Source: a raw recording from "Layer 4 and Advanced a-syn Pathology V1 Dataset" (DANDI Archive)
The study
Alpha-synuclein preformed fibrils, which seed Lewy-like aggregates, were injected into mouse primary visual cortex (V1), and neuronal calcium was imaged there in vivo in layer 4 (Scnn1a-Cre:GCaMP8s mice, 3-6 months later) and at an advanced stage (Thy1-jRGECO1a mice, 11-13 months).

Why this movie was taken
It is one of many recordings collected to follow V1 activity; nobody chose it for what it shows. It is a spontaneous run, with no stimulus stated, in live Thy1-jRGECO1a mouse 1159, 12 months after injection. Whether it received fibrils or was a control is not stated. Two-photon jRGECO1a, a red calcium indicator in excitatory neurons, brightens when they fire; it does not label aggregates. Left: fluorescence, fixed contrast. Right: same field, dF/F above each pixel's 30th percentile, 0% (black) to +25% (white); fine speckle is noise, embossed edges are tissue motion. The clip has 150 frames, 0.4 s apart (0-59.6 s), each averaging 4 raw 10 Hz frames, from raw frames 930-1529 of 3000. Frames were rigidly aligned (largest shift 2 px) and smoothed in time and space, so brief events are blurred; bleaching is uncorrected. Scale and depth are not given; the picture may be rotated or mirrored.

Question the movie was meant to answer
Is there any spontaneous calcium activity in this field during this minute, and if so where, when and how synchronous is it?

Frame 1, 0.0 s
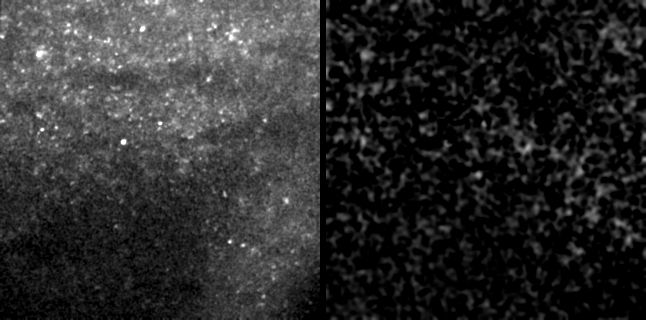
The excitatory neurons of this visual cortex carry jRGECO1a in their cytoplasm. When a neuron fires, voltage-gated channels admit calcium, the indicator brightens within tens of milliseconds, and the signal then falls as pumps clear the ion; in V1 of Thy1-jRGECO1a mice the half-decay is only 0.11-0.18 s (PMC6181368), so a signal lasting a second or more usually means continued firing. Even without a stimulus, cortical neurons normally fire, either sparsely or in waves of shared drive set by recurrent and thalamic input and by arousal. In other work, fibril-seeded alpha-synuclein raised spontaneous activity and synchrony in somatosensory cortex (PMC8643497), but this animal's treatment is unknown, so the recording can only test whether its neurons are active, where, and how closely together.

At this moment the network looks near rest. The dF/F map is mostly noise-like speckle, with a faint, loose band of slightly raised signal in the tissue on the right of the close-up; it could be weak neuropil activity or the tail of an earlier event. No cell body stands out as firing. Baseline fluorescence is a diffuse haze, probably intermingled dendrites and axons, dotted with compact bright puncta. These are probably unresponsive indicator accumulated in lysosomes, which jRGECO1a forms in V1 neurons (PMC4846379), or age-related lipofuscin, and brightness alone does not make them active. The dimmer tissue may lie under a vessel or express less indicator.

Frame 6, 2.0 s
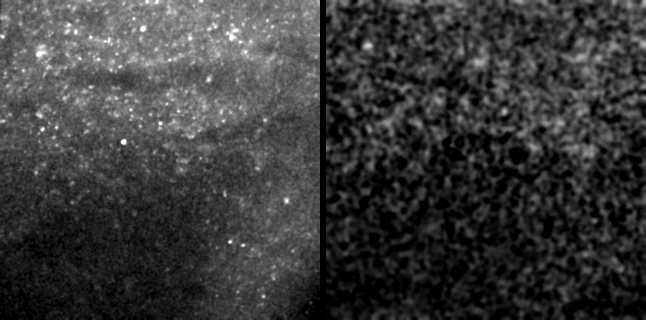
The network leaves rest, and one part of it leads. In the right-hand strip of tissue the jRGECO1a signal climbs from about 0.8 s and peaks at 1.2 s, roughly 4% above its resting level, while the tissue on the left is still at baseline. The rest follows: by 1.6 s the rise is widespread, and by 2.0 s it is strongest across the brighter, indicator-rich tissue (4-6%) while the strip is already declining; the dim region rises by about half as much. Diffuse signal without sharply outlined cell bodies suggests calcium entering many intermingled dendrites and axons together, probably from recurrent or thalamic input, or an arousal shift. The lag of about 0.8 s between strip and left side is larger than the smoothing, so the drive either spread slowly or reached the two regions separately.

A few compact spots stand out. One persists from 0.8 to 2.0 s, while another peaks near 1.2-1.6 s and then fades into its surroundings; these may be active somata or dendrites. The puncta neither shift nor lose sharpness, so a focus change is an unlikely cause of the rise, and its speed makes drift or bleaching unlikely too. A blood-volume change cannot be excluded.

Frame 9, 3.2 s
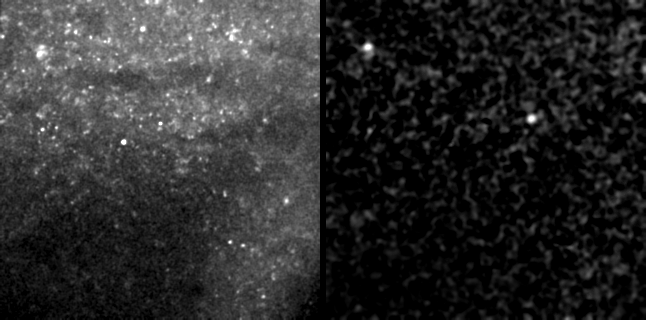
The shared activity subsides while two small sources become strongly active. The diffuse jRGECO1a signal is already weaker at 2.4 s, lingers longest in the indicator-rich tissue around the second source, and is near baseline by 3.2 s. That fall over about a second fits calcium being pumped out after a brief volley and makes a slower blood-volume change less likely; a transient focus shift remains possible.

One source, beside a bright cluster, climbs sharply between 2.0 and 2.4 s, then weakens slightly by 3.2 s. The other is faint at 2.4 s, strong by 2.8 s and still bright at 3.2 s, so its rise lags by roughly 0.4 s. Each is probably a small soma or a dendritic segment firing repeatedly, since its signal outlasts the surrounding decline. Neighbouring puncta stay dark in dF/F, which argues against motion. Both overlap the tail of the population event but are not tightly synchronous; whether that event triggered them is unknown.

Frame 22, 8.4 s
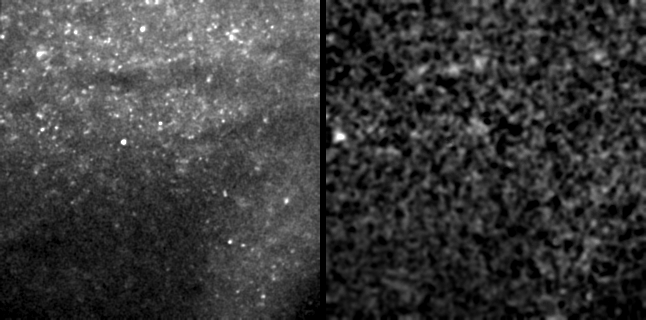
The network falls quiet between volleys, then a second diffuse rise builds. Both compact sources lose most of their calcium signal by 4.0 s, while a few foci farther right in the indicator-rich tissue flicker, one of them from 3.6 to about 5 s. The source beside the bright cluster bursts again at 5.6-6.4 s, as strongly as before, when the indicator-rich neuropil is near baseline, and has faded by 6.8 s. This neuron or dendrite can therefore fire without a visible field-wide event. A small source in the right-hand strip joins at 6.0 s with a slight rise in the strip around it.

By 7.6 s jRGECO1a signal has risen 3-4% through the indicator-rich tissue while the strip is still at baseline; the strip and the dim region follow by 8.4 s, about 0.8 s later, with rises of 4-5%. It probably reflects another volley of shared input, about 6 s after the first. This order is the reverse of the first volley, which led in the strip, so the drive has no fixed direction of spread. A new source at the left edge is bright at 7.6 and 8.4 s, overlapping this rise. The puncta stay sharp, so a focus change does not explain this onset.

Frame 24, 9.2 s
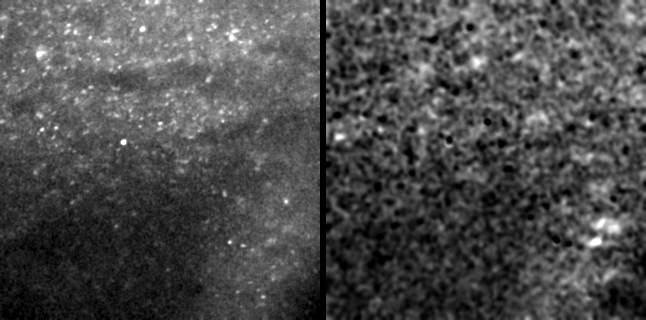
The shared volley strengthens and a new local group of sources joins it. The jRGECO1a signal, which began in the indicator-rich tissue, steps up everywhere between 8.4 and 9.2 s: it reaches about 8-9% in the indicator-rich tissue, 9-10% in the right-hand strip and nearly 7% in the dim region. The dim region therefore takes part almost in proportion to its baseline; the dF/F map damps dim pixels and understates it. The strip joined late but has caught up, which fits several regions being driven together more than a wave from one side.

Two adjacent patches in the strip switch on by 8.8 s and strengthen by 9.2 s. The lower, more compact one sits where the small source fired at 6.0 s, so it is probably the same cell; the upper, broader one is a neighbour recruited by the same input. No bright punctum sits on them, making punctum motion an unlikely cause. The left-edge source stays strong at 8.8 s but weakens as the volley grows, so it is only loosely coupled to it. The puncta lose about a tenth of their sharpness by 9.2 s, so a focus shift may add to the diffuse rise.

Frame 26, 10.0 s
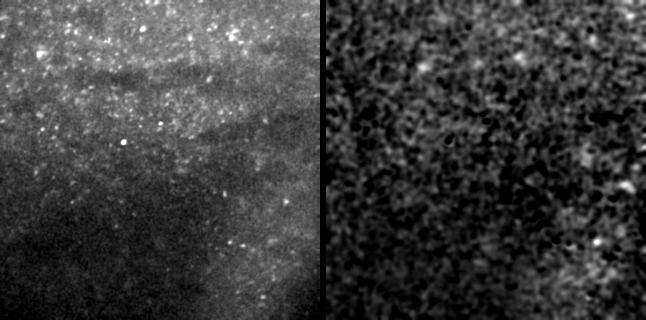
The second volley ends, leaving a few local sources active. jRGECO1a signal stays raised across the indicator-rich tissue at 9.6 s, then falls widely by 10.0 s, lingering mainly in the strip beyond the dim region. This probably reflects calcium clearance once the shared input stops, though so broad a drop, mostly within 0.4 s, could include a small focus shift.

The two adjacent patches in that strip now separate: the broader one fades from 9.6 s and is largely gone by 10.0 s, while the compact one keeps a small, bright core. They therefore probably belong to different cells, or to compartments that clear calcium differently. Farther along the right edge, a new source is weak at 9.6 s and strong at 10.0 s, rising as its surroundings fall; it lies beside a punctum, not on it. In the indicator-rich tissue, one spot fades while two flanking it brighten by 9.6 s and outlast the volley. The left-edge source is gone by 9.6 s. Individual firing is thus staggered around the shared event.

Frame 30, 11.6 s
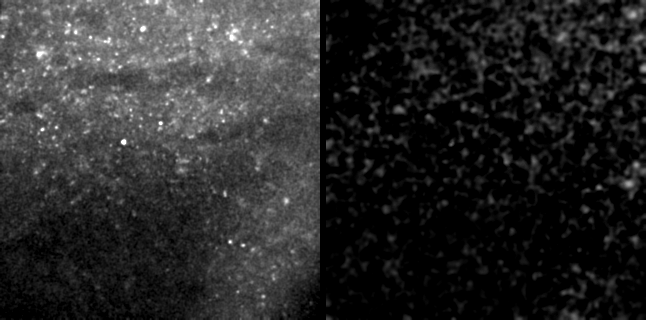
The network settles back toward rest, while a few cells or processes along the right side keep firing on their own schedule. The compact core in the strip and one of the two flanking spots in the indicator-rich tissue have lost most of their calcium by 10.4 s; the other flanking spot fades more slowly and is traceable until about 11.2 s, more than a second after the volley collapsed, which suggests continued firing.

The right-edge source behaves differently: its jRGECO1a signal dips at 10.4 s, recovers by 10.8 s, peaks again at 11.2 s and is fading at 11.6 s. Renewed calcium entry, probably a second burst, explains this better than slow clearance alone. Its outline lengthens sideways at 10.4-10.8 s, perhaps a dendrite or a neighbour joining in. Another source, at the far end of the strip, appears at 10.4 s, is bright at 10.8-11.2 s and is gone by 11.6 s.

A small regional rise accompanies these sources at 10.8-11.2 s in the strip and the right-hand indicator-rich tissue, by 1-2% and hardly on the left. The drop that follows is largest in the strip and the dim region and coincides with the puncta regaining their sharpness, so restored focus probably contributes.

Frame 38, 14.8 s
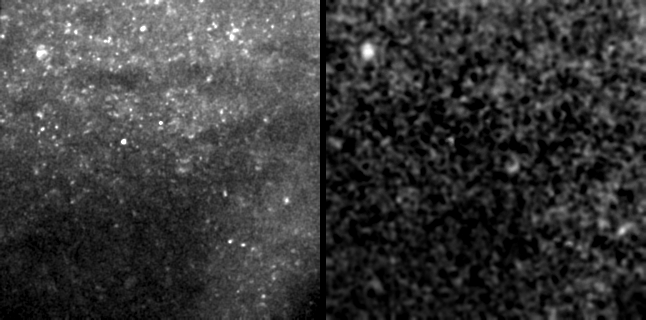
The network rests for about 2 s, then a third diffuse rise begins, some 5 s after the second volley strengthened. jRGECO1a signal is lowest around 12.0-12.8 s, when the right-edge source has gone quiet, creeps up by 13.2-13.6 s, and is clearly raised by 14.4-14.8 s. Relative to its own baseline the tissue rises almost evenly, by 4-5% in the indicator-rich tissue and strip and slightly less in the dim region, which fits another shared neuropil volley. The puncta stay sharp and in place, so focus is not a likely cause this time.

One compact source on a bright, soma-sized body at the left of the indicator-rich tissue starts earlier. It is faint at 12.0 s, clearer at 12.8 s, weaker by 13.6 s, then much brighter at 14.4-14.8 s. It overlaps the source that fired beside this bright cluster at 2.4-3.2 and 5.6-6.4 s, so one cell, or two that overlap, is probably firing repeatedly: modestly alone, then strongly with the shared input. Another source, in the right-hand indicator-rich tissue, is active near 12.4 s and again at 14.0-14.8 s.

At 14.8 s a short source lights in the right-hand strip, and a small ring appears near the dim region's border. No displacement could produce it, so it is probably active cytoplasm around a nucleus.

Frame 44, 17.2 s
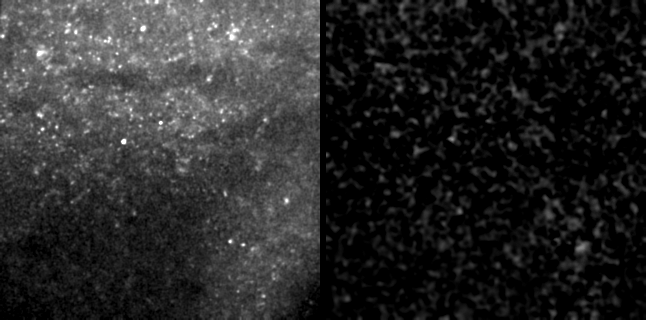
The third volley ends quickly and the network returns to rest, with one local source then firing alone. jRGECO1a signal falls widely by 15.2 s, lingers mainly along the right-hand strip until 15.6 s, and is low everywhere by 16.0-17.2 s. The strip also lingered after the second volley, perhaps because its input ends later. The puncta neither move nor change sharpness during this fall, so calcium clearance after the input stops is the likelier cause.

The soma-sized body on the left is already much weaker at 15.2 s and nearly gone by 15.6 s, which suggests its burst stopped with the shared input. The short source in the strip instead becomes more compact and peaks at 15.2 s, then fades. The small ring blurs and disappears within about a second, as expected of a brief, weak response in one cell.

A different source in the strip, beside a pair of puncta, is faint at 16.4 s, bright at 16.8 s and fading at 17.2 s. This cell or dendrite probably fired independently, since the surrounding neuropil stayed quiet.

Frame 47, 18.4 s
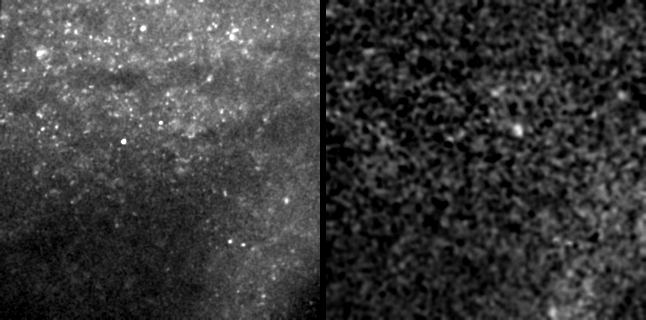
The network is briefly silent, then begins a fourth shared rise about 4 s after the third became clear. By 17.6 s the source beside the paired puncta in the strip has lost its calcium signal and the tissue is at its quietest. A faint rise at 18.0 s becomes widespread by 18.4 s: the strip gains about 8% over its level at 17.6 s, the dim region about 6%, and the indicator-rich tissue on the left only 4%. This again suggests a volley of input to the neuropil, here with a right-sided bias but starting everywhere within one 0.4 s step, so no spread can be seen. The tissue does not move and the puncta stay sharp as it begins, so a mechanical cause is unlikely.

Two compact sources lead the rise. One, at the lower border of the indicator-rich tissue, is visible at 18.0 s and strong by 18.4 s; the other, at the far end of the strip, follows the same course more weakly. These are probably somata or dendrites recruited early by the same drive, although chance overlap with independent firing is possible.

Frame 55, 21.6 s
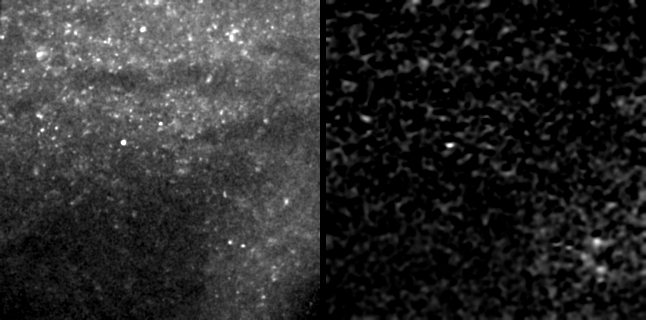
The fourth volley peaks at 18.8 s and ends within another 0.8 s, and activity passes to small, separate groups. The source at the lower border of the indicator-rich tissue has mostly faded by 18.8 s, just as the strip's diffuse signal is highest, so that cell or dendrite probably fired only briefly at the volley's onset. By 19.6 s the strip is quiet too.

Within the indicator-rich tissue, a source only faint at 18.4 s is visible again at 19.6 s, bright at 20.0-20.4 s and gone by 21.2 s. A weak diffuse rise of 3-4% accompanies it in the indicator-rich tissue, with less in the strip, suggesting more regional input than in the earlier volleys.

The strip then activates while the rest of the field is near its quietest. One source, lying near puncta, is bright at 21.2 s; a second joins by 21.6 s as the first weakens, with a faint patch between them. The second sits where the strip's compact source fired in the second volley, so it is probably that same cell active again, and the first a neighbour. The whole tissue steps sideways between 20.0 and 20.8 s, which explains the sharp, flattened signal on the brightest punctum and the edges on the paired puncta, but not these two sources.

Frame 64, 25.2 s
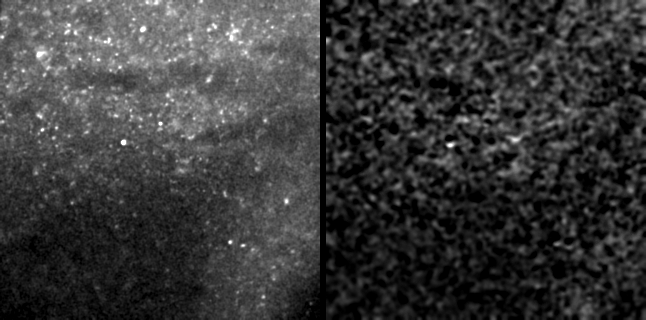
Local firing in the strip peaks, the network falls quiet, and a fifth shared rise begins about 6 s after the fourth. The strip source that joined second, at 21.6 s, is intensely bright at 22.0-22.4 s, when its local fluorescence is more than half above baseline, while the one that led has faded; it is weak by 22.8 s and gone by 23.2 s. The two therefore fire in sequence and are probably different cells. The bright one is the compact strip source of the second volley, now bursting while the neuropil is almost silent.

The soma-sized body on the left regains signal from 22.8 s, peaks at 24.0 s and fades as the volley grows, so its link to shared input is looser than it seemed in the third volley. The diffuse jRGECO1a rise appears at 24.0 s in left and central indicator-rich tissue while the strip stays near baseline, then reaches the strip at 24.4 s and is widespread by 24.8-25.2 s. Like the second volley, this start argues against a fixed right-sided origin.

A short, curved source beside a dark streak also brightens then. It exceeds what the present tissue offset would produce, so it is probably an active process, with motion adding its dark flanks.

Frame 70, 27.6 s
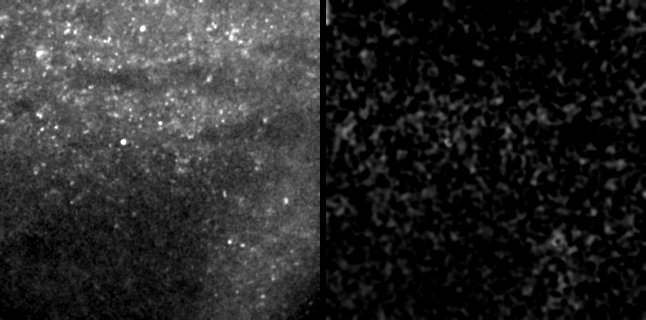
The fifth shared volley peaks, then ends with the network at one of its quietest points. jRGECO1a signal is highest across the indicator-rich tissue at about 26.0-26.4 s, some 6-7% up, falls from 26.8 s and is low everywhere by 27.6 s. The strip peaks 0.4-0.8 s later, at 26.4-26.8 s, and the dim region rises by less than 3%, so this volley is biased to the indicator-rich tissue. Sharpness is unchanged; the tissue slides back sideways at 27.2-27.6 s, after the fall has begun, so calcium clearance is the better explanation.

Several sources join near the peak, but in sequence. The soma-sized body on the left, which had faded as the volley began, fires again from 25.6 s and peaks at 26.0 s, so its earlier burst did not mean it was uncoupled from this volley. On the right, one source is bright at 26.0-26.4 s; its neighbour appears at 26.4 s and outlasts it at 26.8 s, probably as a separate cell or compartment.

In the strip, a thin, branching signal at 26.0 s gives way to a bright spot at 26.4-26.8 s, perhaps a dendrite followed by its soma; the spot is again the cell that burst at 22 s. The curved source fades before the peak, and the punctum's dark-edged crescent remains probable motion.

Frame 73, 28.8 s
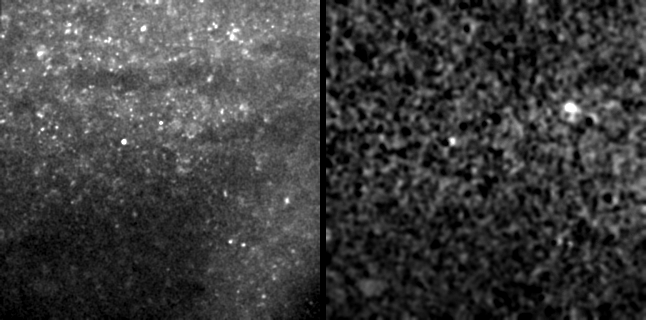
One neuron or dendrite in the right-hand indicator-rich tissue fires strongly just before a sixth diffuse rise, about 4 s after the fifth became widespread. Its jRGECO1a signal is faint at 28.0 s, saturates the dF/F scale by 28.4 s and stays there at 28.8 s. A new patch also appears there in the raw fluorescence, so calcium entry is much likelier than motion, and the same spot had flickered more weakly around 4 s. A small extension beneath it at 28.8 s could be an adjoining process.

The diffuse signal is widespread by 28.4-28.8 s, at 4-6% in the indicator-rich tissue, strip and dim region alike. Another shared volley is probable. The puncta keep their sharpness but slide sideways during the rise; many look dark in dF/F, as inert structures would inside a brightening haze, so a focus shift is not needed to explain the volley.

A source by the paired puncta brightens at 28.0-28.4 s and then fades. It is a soft patch next to a punctum and far brighter than the small displacement could produce, so it is probably a brief burst in a cell there. The spot on the brightest punctum's edge is probably displacement. A faint, soma-sized patch in the dim region from 28.4 s may be a weakly active cell there.

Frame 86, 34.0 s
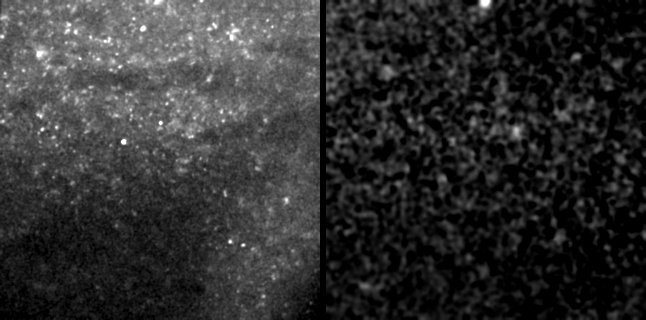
One neuron in the right-hand strip fires strongly during a seventh shared rise, only about 2 s after the sixth. The sixth has only partly subsided by 29.6 s, when its leading source has dimmed to faint traces. At 30.0-31.2 s an oval, soma-sized body near the paired puncta saturates the dF/F scale, and its raw fluorescence rises by most of its baseline, so calcium entry is much likelier than motion. It is the same strip cell that burst at 22.0-22.4 s. A halo of raised signal around it suggests that nearby neuropil was driven too. The strip's haze peaks at 30.4 s and has halved by 31.2 s, whereas the left and central indicator-rich tissue peaks at 31.2-31.6 s, so the drive reaches, or is sustained in, the two regions about 1 s apart.

The signal dips at 32.4 s without returning to rest, then rises again at 33.2 s, mostly on the left. A source in the central indicator-rich tissue emerges at 31.2 s, is clearest at 33.2 s with this second, left-sided rise, and weakens by 34.0 s. At 34.0 s the right side is very quiet, yet a source at the top edge saturates. The tissue is still and the rest of that border is unchanged, so it is more likely a cell firing at the edge of the field than movement into view.

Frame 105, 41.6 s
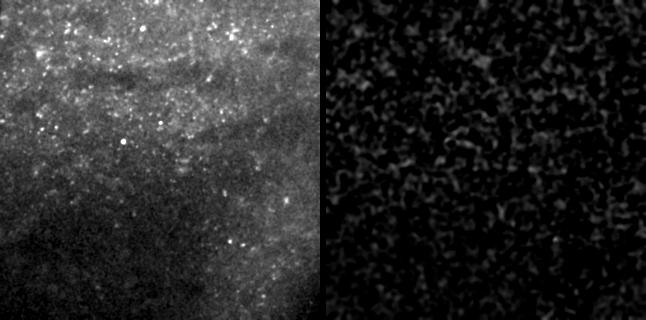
The network spends this interval mostly near rest, with weak regional activity, one brief pair of firing sources, and no field-wide volley as strong as the earlier ones. The last left-sided rise and the top-edge source are both gone by 35.2 s.

At 36.4 s jRGECO1a signal is slightly raised along the right-hand strip, with a soma-sized patch beside the paired puncta, while the far indicator-rich tissue is nearly silent. By 37.6-38.0 s the bias has reversed: the left indicator-rich tissue has gained 4-5% since 36.4 s, the central tissue about half as much and the right-hand part less still, while the strip has fallen. Input therefore probably reaches these regions partly independently.

At 39.2 s two compact sources in the right-hand indicator-rich tissue are active together, one much brighter, and both are gone by 40.4 s. The brighter one lies where a source saturated at 28.4 s, and the weaker one where a source fired at 26.0 s, so the same two cells or dendrites can fire in different combinations. A weak rise in the strip and dim region accompanies them. The weak spot by the paired puncta at 40.4 s exceeds what motion would give and may be faint firing; the thin curve by the brightest punctum at 41.6 s is probably motion.

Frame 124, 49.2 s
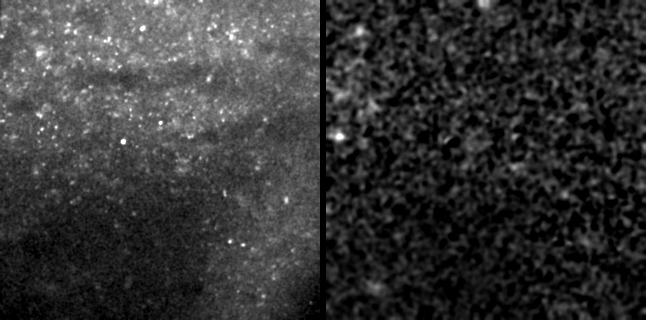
The network stays mostly silent for about 7 s while single neurons or dendrites fire one after another, then a shared rise returns by 49.2 s. A source at the strip's right edge is faint at 44.0 s and strong at 45.6 s, alongside a weak rise in the strip and neighbouring dim region. As it fades, a source in the right-hand indicator-rich tissue peaks at 46.4 s, after a small field-wide rise at 46.0 s, and is still bright at 46.8 s when the neuropil has sunk to the quietest level of the interval, which lasts to 48.4 s. At 48.0 s the strip cell that saturated at 30.4-31.2 s lights again, with a weaker neighbour. Local firing therefore does not require a visible volley.

By 49.2 s jRGECO1a signal has jumped about 6% across the field, dim region included, ending modestly highest on the left of the indicator-rich tissue. The left-edge source that fired at 8 s is already bright at 48.4-48.8 s and saturates now, with another above it active. This probably marks shared input with a slight left-sided bias, again against a fixed right-sided origin. The soma-sized patch in the dim region is faintly active again, as at 28.4 s. The top-edge source flares at 43.6 and 49.2 s without matching tissue movement, so it is probably firing; the spot on the brightest punctum is probably motion.

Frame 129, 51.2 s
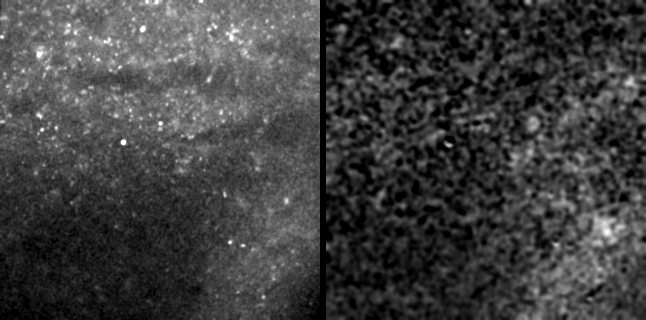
The weak left-biased rise ends, and within about 1 s a new shared volley begins on the opposite side of the field. Three sources on the left fire in succession. The left-edge source stays strong at 49.6 s and fades by 50.0 s, as a second one above it peaks; a third, farther in, is visible by 50.4 s, brightest at 50.8 s and fading at 51.2 s. These are probably separate neurons or dendrites, because each peaks at a different moment: the first with the shared rise, the second as it subsides, and the third as the next one begins.

The indicator-rich tissue is near its quietest at 50.4 s, when the strip has already begun to rise. By 50.8 s jRGECO1a signal has jumped along the right-hand strip, and at 51.2 s it is stronger there, about 10% above its baseline against 4-5% in the indicator-rich tissue, with a bright core inside a soft halo, probably a cell and its neuropil driven together. The switch from left to right supports partly independent regional input.

The crescent on the brightest punctum flips sides and the paired puncta gain dark edges at 50.8 s, so the tissue moved as the volley began. An animal movement or arousal shift could cause both, and a focus change may exaggerate the weaker diffuse rise elsewhere.

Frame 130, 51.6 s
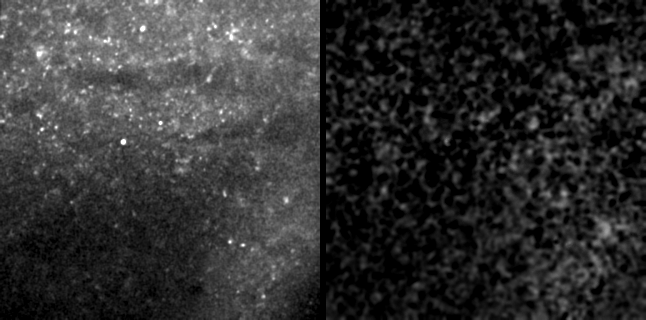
The right-sided volley is already ending, less than a second after it began. jRGECO1a signal falls across the whole field by 51.6 s, including the dim region, but stays faintly raised along the right-hand strip, which also lingered after the second and third volleys. Its input there probably stops slightly later, or its calcium clears more slowly.

The bright core in the strip loses most of its signal but remains as a soft, soma-sized patch while its halo shrinks. Calcium is probably being cleared from that cell and its neuropil after a short burst. An oval source at the edge of the right-hand indicator-rich tissue dims less than its surroundings, so it may be a weakly active cell.

The edge signals on the brightest punctum and paired puncta nearly vanish at the same time, suggesting that the tissue moved back. Some of this abrupt, field-wide drop may therefore be restored focus, although motion alone would not easily explain the lingering soma-sized patch.

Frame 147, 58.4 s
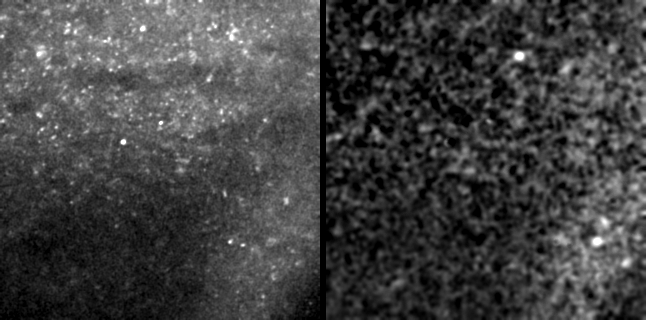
The network passes through one volley, a near silence filled by single cells, and then another shared rise. At 52.8 s jRGECO1a signal is raised in the left and central indicator-rich tissue and the strip, and the soma-sized body on the left fires. By 54.0 s the rise is widespread, that body is stronger and a source low in the strip saturates. By 55.2 s the neuropil is almost silent, yet the low strip source is still bright and lasts until about 56.4 s. A small ring-like outline in its raw fluorescence favours an active soma over motion, and more than 2 s of signal, many times the indicator's decay time, means repeated firing.

A second strip source is visible at 56.0 s, peaks near 56.4-56.8 s while the neuropil is still quiet, weakens by 57.2 s and saturates again at 58.0-58.4 s, with two neighbours active and the strip's haze strongly raised. It occupies the same spot as the cell that fired at 22.0, 30.4 and 48.0 s. This one neuron therefore bursts alone before the visible rise, then again as the strip is driven; whether it helps start the rise is unknown. Across this minute, activity combines loosely synchronous, regionally biased volleys with independent local firing by cells that return repeatedly.

